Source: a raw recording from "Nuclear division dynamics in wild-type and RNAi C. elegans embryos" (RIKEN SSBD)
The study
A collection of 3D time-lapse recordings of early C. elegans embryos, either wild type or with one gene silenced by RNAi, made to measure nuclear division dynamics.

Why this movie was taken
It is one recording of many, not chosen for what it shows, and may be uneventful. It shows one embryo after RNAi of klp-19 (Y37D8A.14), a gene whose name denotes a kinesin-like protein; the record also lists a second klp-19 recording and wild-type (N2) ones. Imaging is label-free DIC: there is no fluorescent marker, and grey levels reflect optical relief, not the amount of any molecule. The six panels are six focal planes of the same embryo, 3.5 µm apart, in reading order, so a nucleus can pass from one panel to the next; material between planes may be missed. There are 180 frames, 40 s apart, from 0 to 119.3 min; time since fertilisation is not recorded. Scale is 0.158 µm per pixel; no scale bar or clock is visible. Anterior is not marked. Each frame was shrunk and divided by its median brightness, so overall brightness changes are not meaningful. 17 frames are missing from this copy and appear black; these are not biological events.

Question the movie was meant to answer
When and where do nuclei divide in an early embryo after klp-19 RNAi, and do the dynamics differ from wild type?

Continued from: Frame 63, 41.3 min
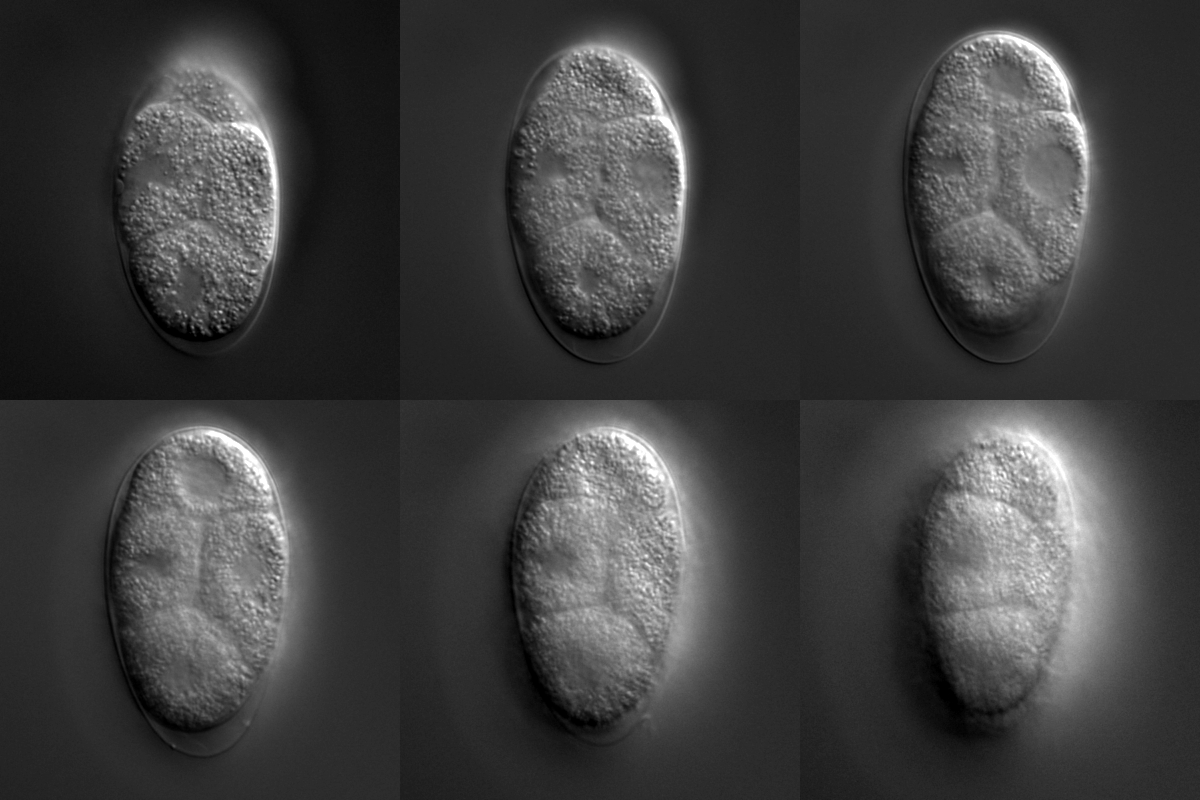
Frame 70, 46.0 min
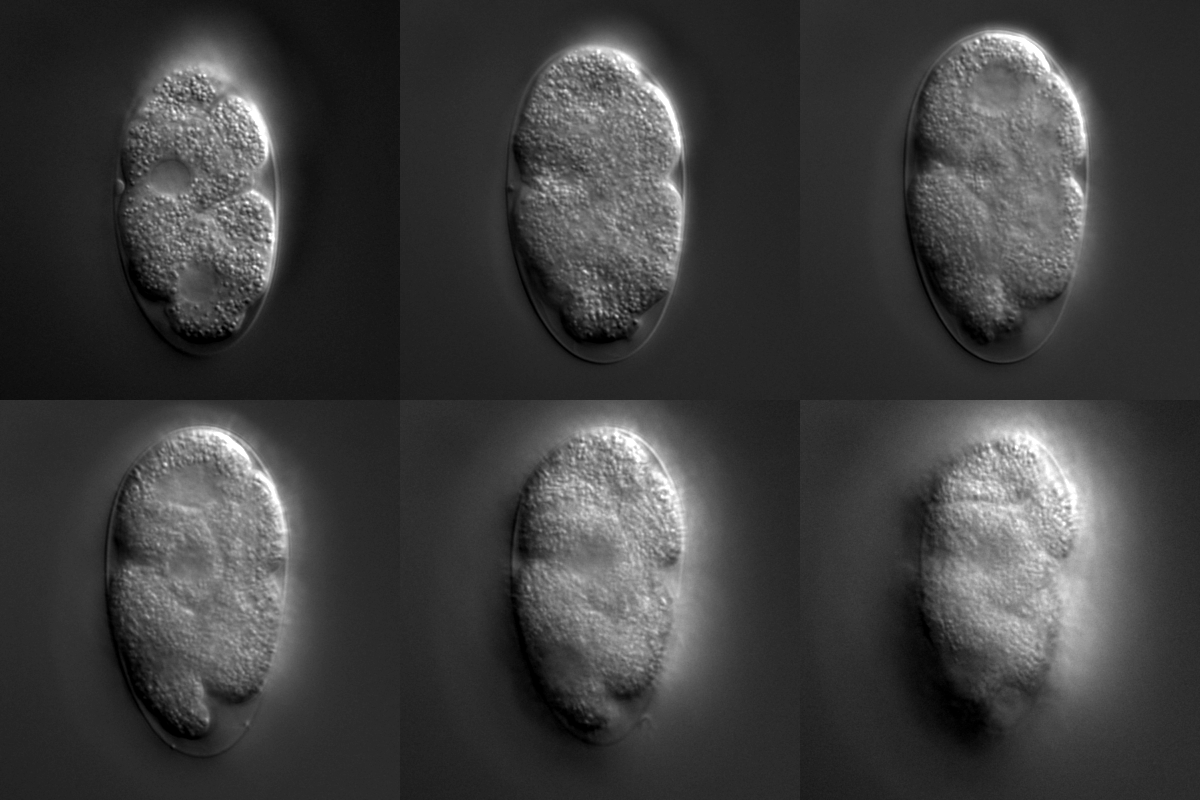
EMS has divided its nucleus out of view and is now cleaving, while the AB daughters have completed mitosis and are rebuilding nuclei. EMS's round nucleus is still visible at 42.7 min but gone by 44.0 min, marking envelope breakdown. By 46.0 min a furrow notches its ventral flank, separating a presumptive posterior E beside P2 from an anterior MS, though cleavage may be incomplete in depth. In wild type, Wnt and MES-1/SRC signalling from P2 helps set this axis.

Round nuclei now sit in the shallow daughters of both ABa and ABp, and another lies deeper in what is probably ABp's other daughter, supporting the earlier depth-wise division. ABa's shallow daughter narrows into the anterior shell, while the other presses posteriorly along the dorsal flank. This offset resembles the wild-type chiral skew driven by cortical actomyosin.

P2 retains its nucleus, so it still divides last. klp-19 RNAi leaves this order intact; one deep ABa nucleus and fine segregation remain unresolved.

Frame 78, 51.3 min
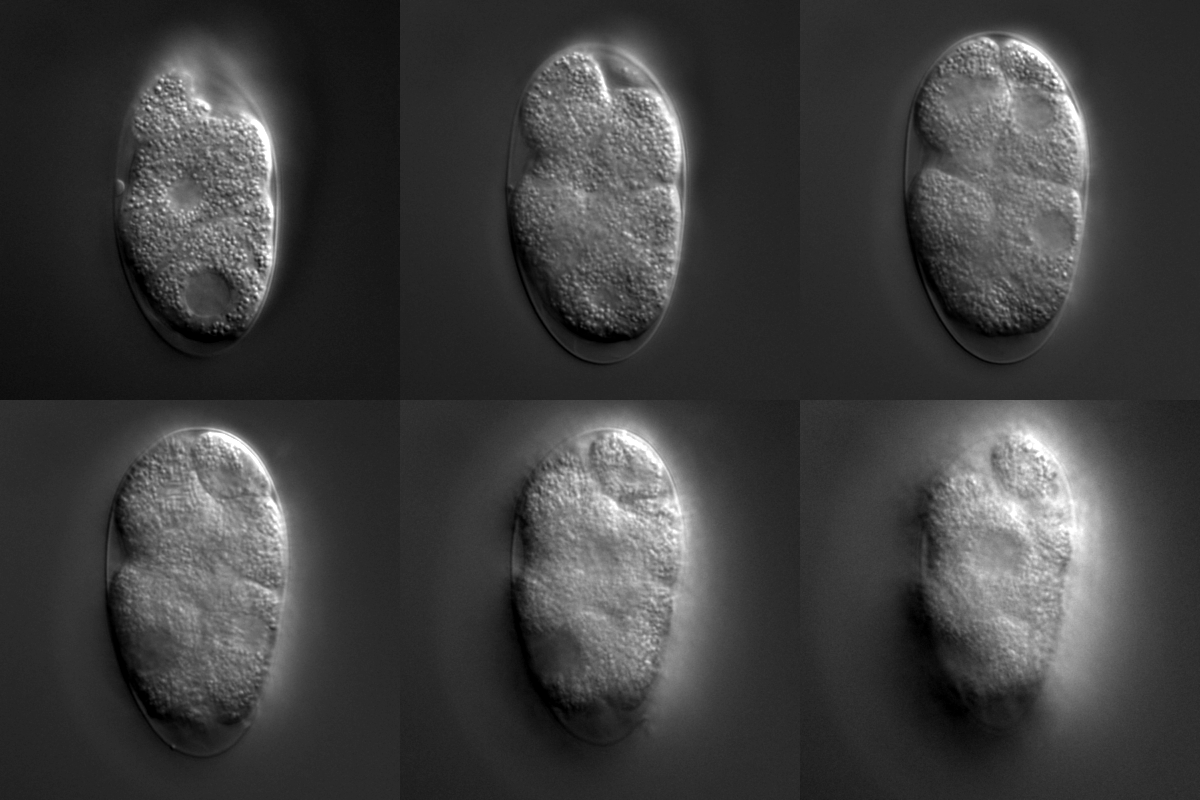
P2 has divided, two to three minutes after EMS, bringing the embryo to about eight cells. Its flattened nucleus, still visible posteriorly at 46.0 min, fades over the next minute or so and is gone by 48.7 min, marking envelope breakdown and mitosis. Two nuclei replace it: one in the larger dorsal lobe from 48.7 min, presumptive C, and a smaller one from about 50 min in a small, deeper cell at the posterior tip, presumptive P3, the germline daughter. A cleft opens above P3 from about 49 min and deepens through 51.3 min, probably as these cells round apart. EMS dividing shortly before P2, and P2 dividing unequally, match wild type.

EMS has completed its division too. By 48.7 min round nuclei lie on either side of the ventral cleavage site, presumptive MS anteriorly and presumptive E posteriorly, and they sharpen as chromatin decondenses and import resumes. One main nucleus apiece argues against gross missegregation after klp-19 RNAi.

Anteriorly, the cleft between ABa's two daughters closes by 48.7 min, probably as mitotic tension relaxes and adhesion spreads. The shallow ABa daughter keeps a large round nucleus near the anterior shell, so these cells are in interphase. The shallow ABp daughter's nucleus looks smaller and irregular at 50.7–51.3 min, more likely because it leaves focus than because it enters mitosis.

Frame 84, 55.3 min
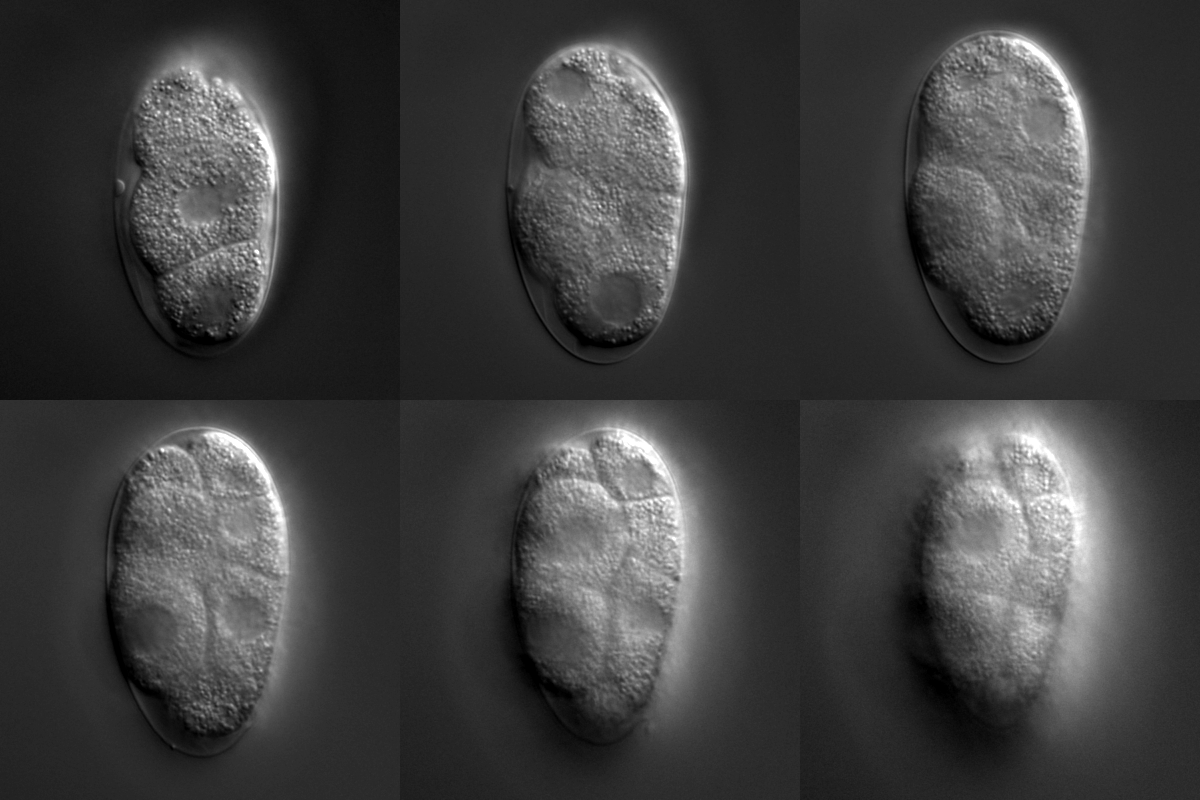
The embryo is in a compact eight-cell interphase, its nuclei enlarging and recentring. No cell completes a division in this interval. The shallow ABp daughter's small, irregular clear area becomes a larger, round nucleus in the same plane by 55.3 min, confirming that it had only been grazed by that plane and that the AB cells were still in interphase.

Allowing for nuclei spanning planes, eight main nuclei fit the wild-type set. Four belong to AB: a large shallow one near the anterior shell and a deeper dorsal one from ABa, and a shallow central one and a deep, more posterior one from ABp. MS and E lie along the ventral flank, C is posterior and dorsal, and the small P3 sits deep at the posterior tip.

C's nucleus rises about one plane by 54–55 min, while MS's and P3's sink slightly, probably through recentring and cell rearrangement. The posterior cleft above P3 fills in by 55.3 min, probably as cortical tension relaxes after P2's division and adhesion spreads the contacts.

Each nucleus looks rounded and single, so this round of divisions shows no gross segregation defect after klp-19 RNAi; small losses or gains of chromosomes would escape DIC.

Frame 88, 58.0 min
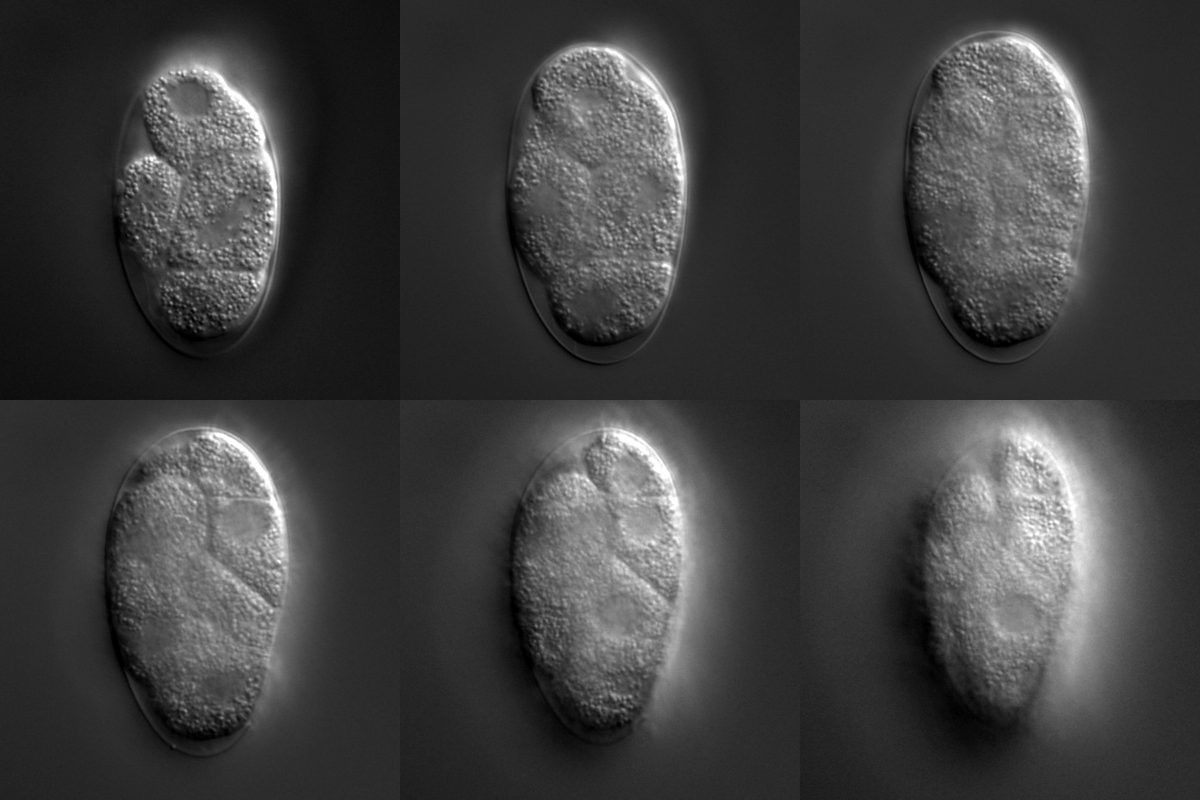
The four AB granddaughters enter mitosis almost together while MS, E, C and P3 stay in interphase, the expected behaviour at the eight-cell stage. The shallow central nucleus, ABp's, turns irregular by 56.0 min and becomes an elongated yolk-free zone by 57.3 min, probably envelope breakdown and spindle assembly. The large nucleus beside the anterior shell gap, the mid-depth dorsal one (both ABa's daughters) and the deep dorsal one (ABp's other daughter) also lose their outlines by about 57–58 min.

A dorsal lobe bulges into the shallowest plane by 58.0 min, probably from mitotic rounding or a spindle elongating in depth; it could instead be a new daughter of the central cell. The four interphase nuclei remain round, but MS's sinks about two planes and C's rises into the shallowest plane, probably displaced by the dividing AB cells.

In wild type, sister AB cells inherit similar amounts of cell-cycle regulators and so divide nearly together, whereas the P1 descendants run more slowly. klp-19 RNAi has not visibly disrupted AB synchrony.

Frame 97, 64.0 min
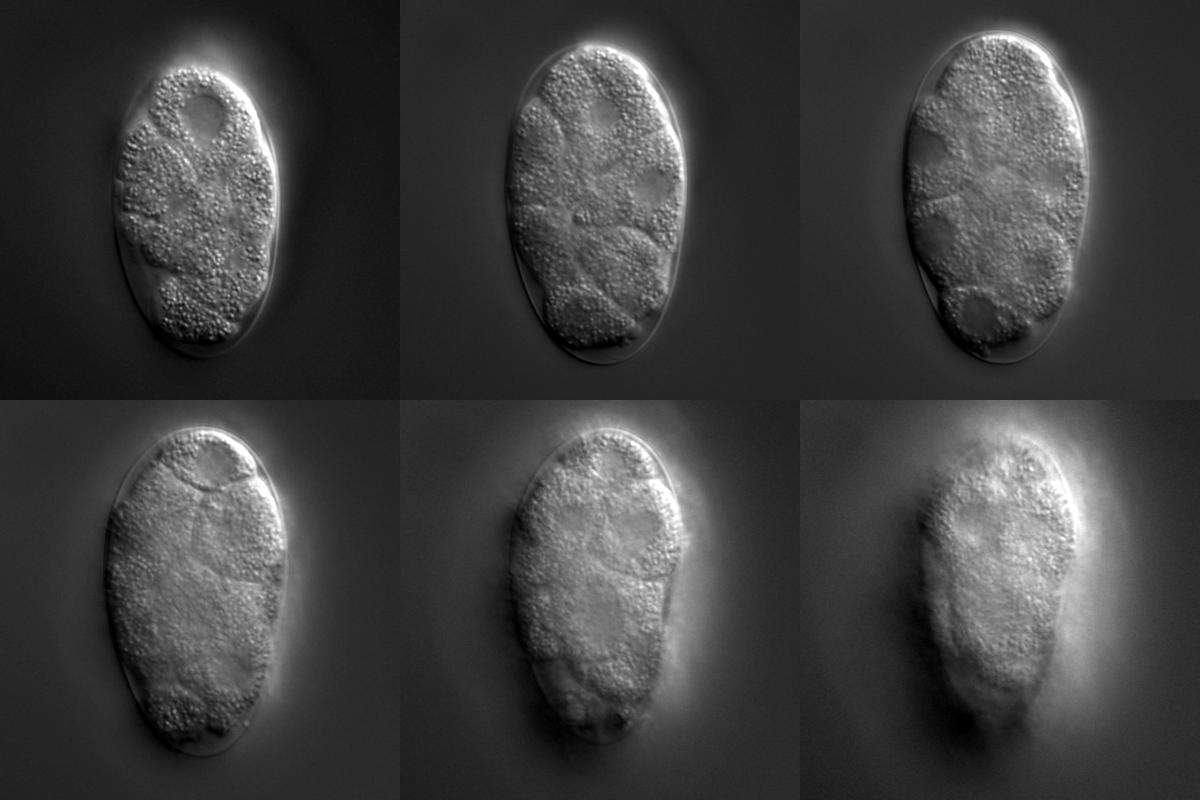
The four AB granddaughters have probably completed cleavage, taking the embryo to about twelve cells. Around 58.7–60.0 min, furrows split the central shallow cell and the cell at the gapped, presumptive anterior end. Small round nuclei are visible in two shallow daughters by 61.3 min and enlarge over the next minute, as chromatin decondenses and nuclear import resumes. By 64.0 min, several nuclei lie along both flanks in the middle planes, with another near the anterior pole; not every daughter can be paired with its sister. Clefts around the anterior cells fill in, probably as mitotic tension relaxes and adhesion spreads.

The large shallow posterior nucleus stays intact, probably C, as does the one in the small terminal cell, probably P3. The deep central nucleus, probably MS, is round at 62.6 min but irregular and blurred by 64.0 min, perhaps starting mitosis; MS and E normally follow the AB cells.

Where resolved, each AB daughter has one main nucleus, so klp-19 RNAi has not grossly disrupted segregation here.

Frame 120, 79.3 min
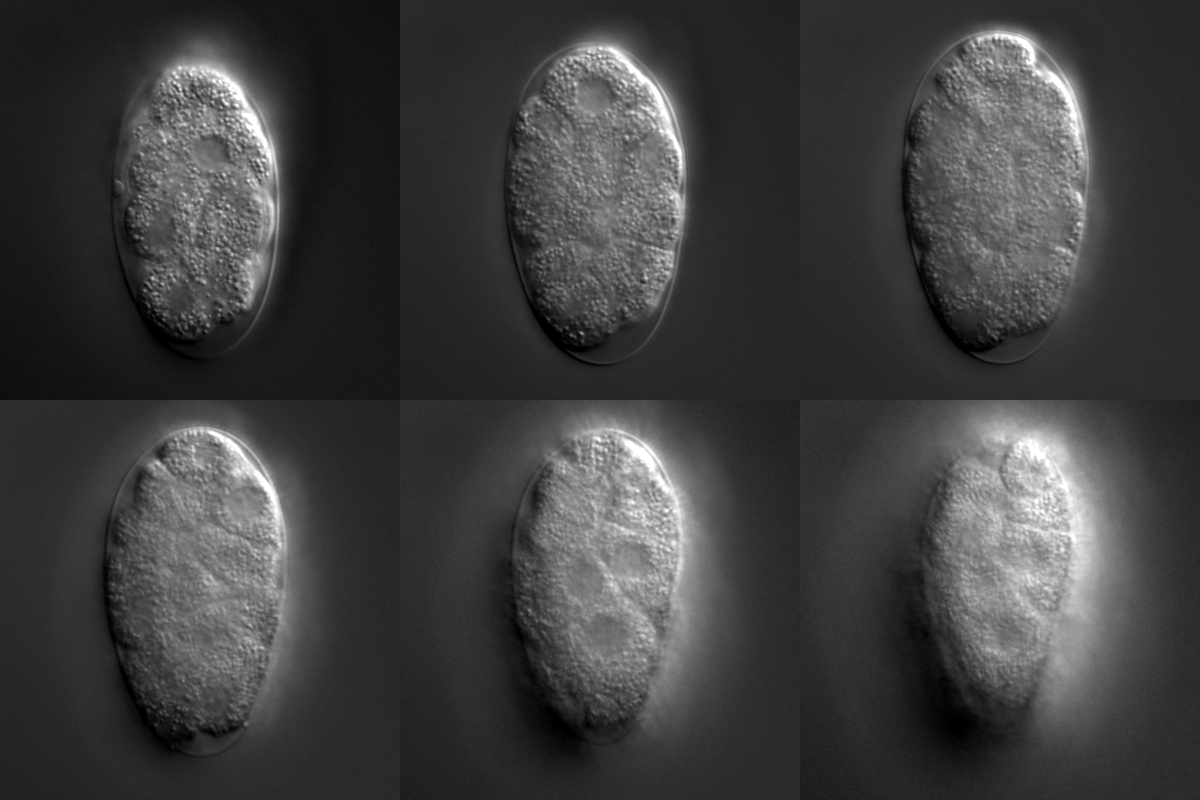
The slower lineages have divided and the AB cells now appear to be entering mitosis together, so the embryo is passing from about fifteen cells toward twenty-four. Between 64.0 and 69.3 min, the deep ventral nucleus called MS is replaced by several smaller ones and new boundaries, supporting its suspected mitotic entry; MS and E have probably both divided, though sisters cannot be paired.

Presumptive C enlarges its nucleus and rounds up, and by 70–71 min its nucleus has given way to a long clear zone, probably the spindle. It then cleaves around 71–73 min. A deep cleft isolates its posterior lobe, and a nucleus is visible in each probable daughter well before 79.3 min. Terminal P3 keeps a clear nucleus until about 75 min and then loses it, and a small rounded profile appears deeper by 79 min, possibly a daughter.

Well-defined nuclei through the shallow and middle planes at 76.6 min have mostly disappeared by 79.3 min, consistent with near-synchronous envelope breakdown in the AB cells. Three deep ventral nuclei, probably MS or E descendants, remain intact. This lineage order resembles wild type, so klp-19 RNAi has not visibly disrupted it.

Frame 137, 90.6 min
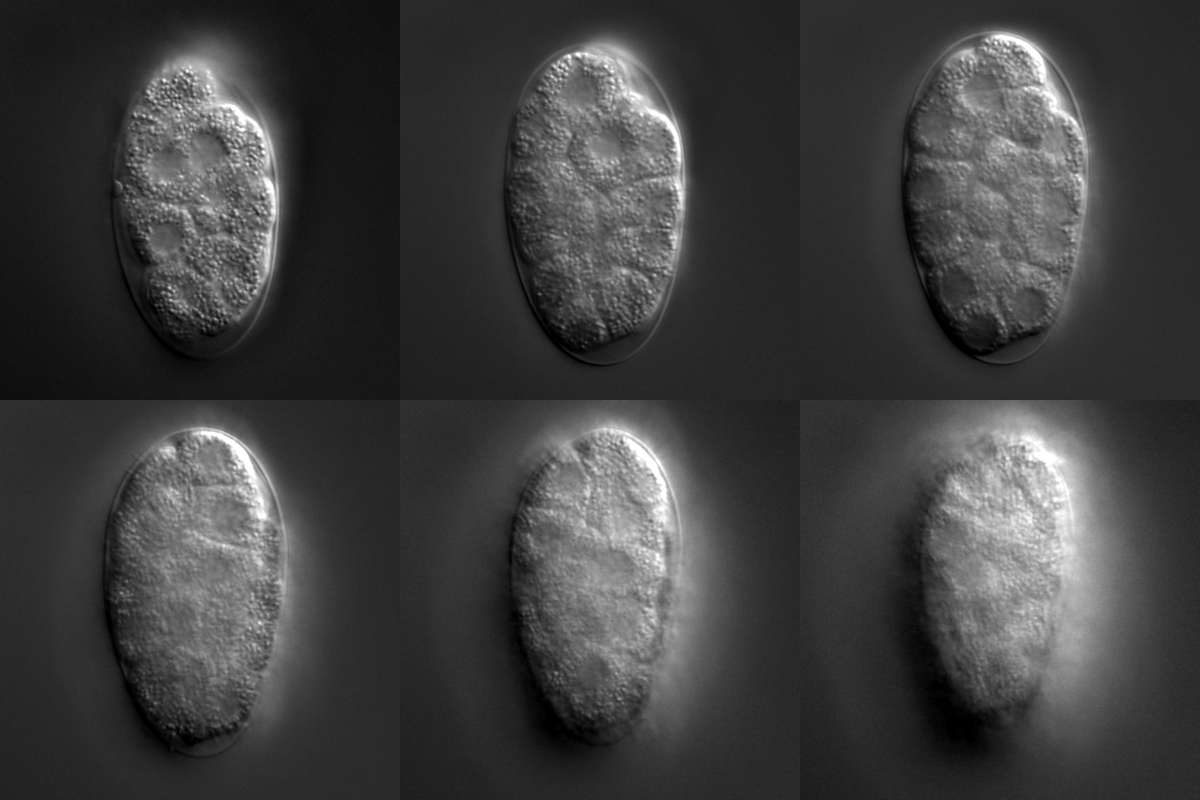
The AB lineage completes another near-synchronous division, taking the embryo to about twenty-four cells or slightly beyond. New boundaries appear between flank cells at 81.3–83.3 min, and small nuclei re-form in the shallow and middle planes. They enlarge through 86.6–90.6 min, as chromatin decondenses and nuclear import resumes. This supports the suspected mitotic entry at 79.3 min.

The posterior dorsal cells, probably C's daughters, stay in interphase with large nuclei. A cleft deepens around the posterior-terminal cell from 85.3 min, but no new nuclear pair shows that it is dividing.

The deep ventral nuclei blur after about 83 min, and transverse boundaries appear by 86.6–88.6 min, so some MS-lineage cells have probably divided. In wild type the two E daughters also move inward around this stage, starting gastrulation; ingression or simple loss of focus could explain the same change.

The resolved nuclei look single and rounded, so klp-19 RNAi has not grossly disrupted this round; small segregation errors remain undetectable.

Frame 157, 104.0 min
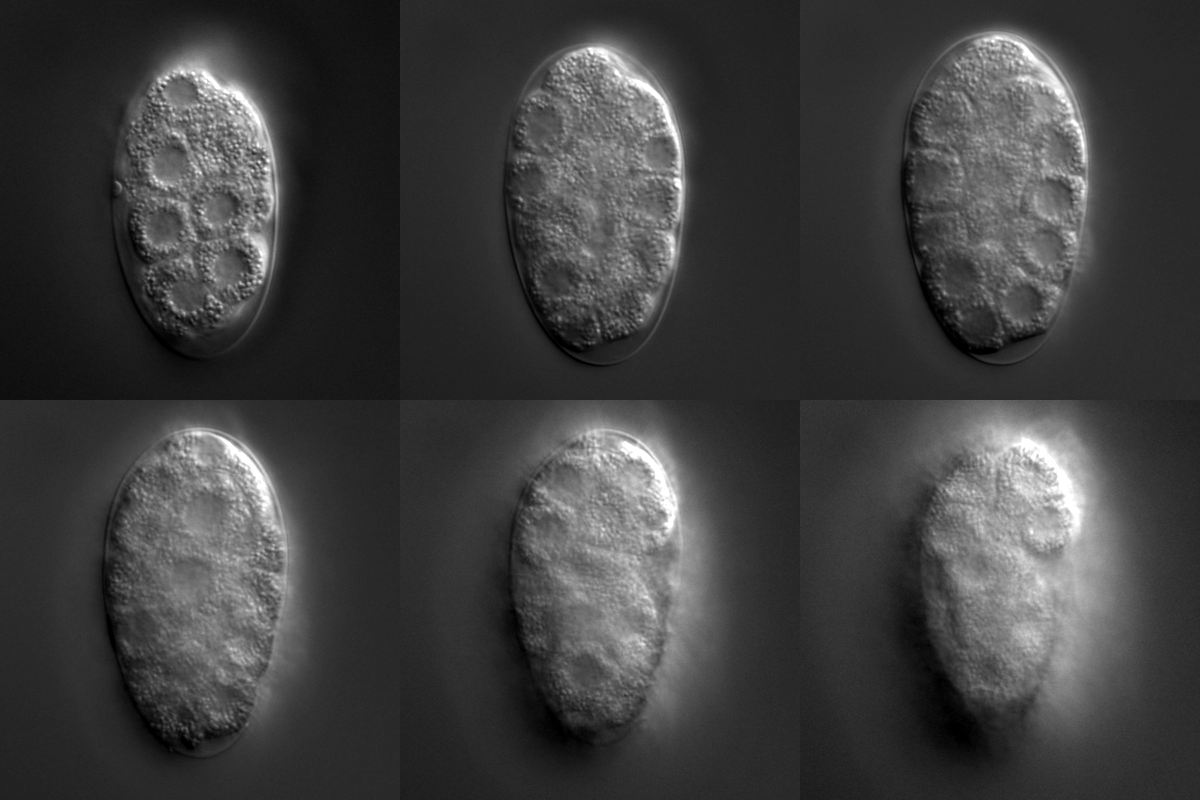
The AB descendants have probably spent this interval in a shared interphase, while the two posterior dorsal cells, presumptive Ca and Cp, divided. Most AB nuclei in the shallow and middle planes become large, round and sharply outlined by 102–104 min, many lined up along both flanks. I see no synchronous loss of nuclei like that at 79 min, fitting a longer AB cycle.

Ca and Cp lose their large nuclei between about 95 and 97 min as their cells round up into two lobes at the posterior pole. A smaller nucleus occupies the posterior tip by 104 min, and the cleft has largely filled in, supporting mitosis followed by relaxation and re-adhesion; not every sister is identified. In wild type this takes the embryo from about 26 to 28 cells.

Faint clear zones now lie centrally in a deeper plane. They could be ingressing E daughters, but their entry was not traced.

The resolved nuclei again look single, with no gross klp-19 RNAi defect.

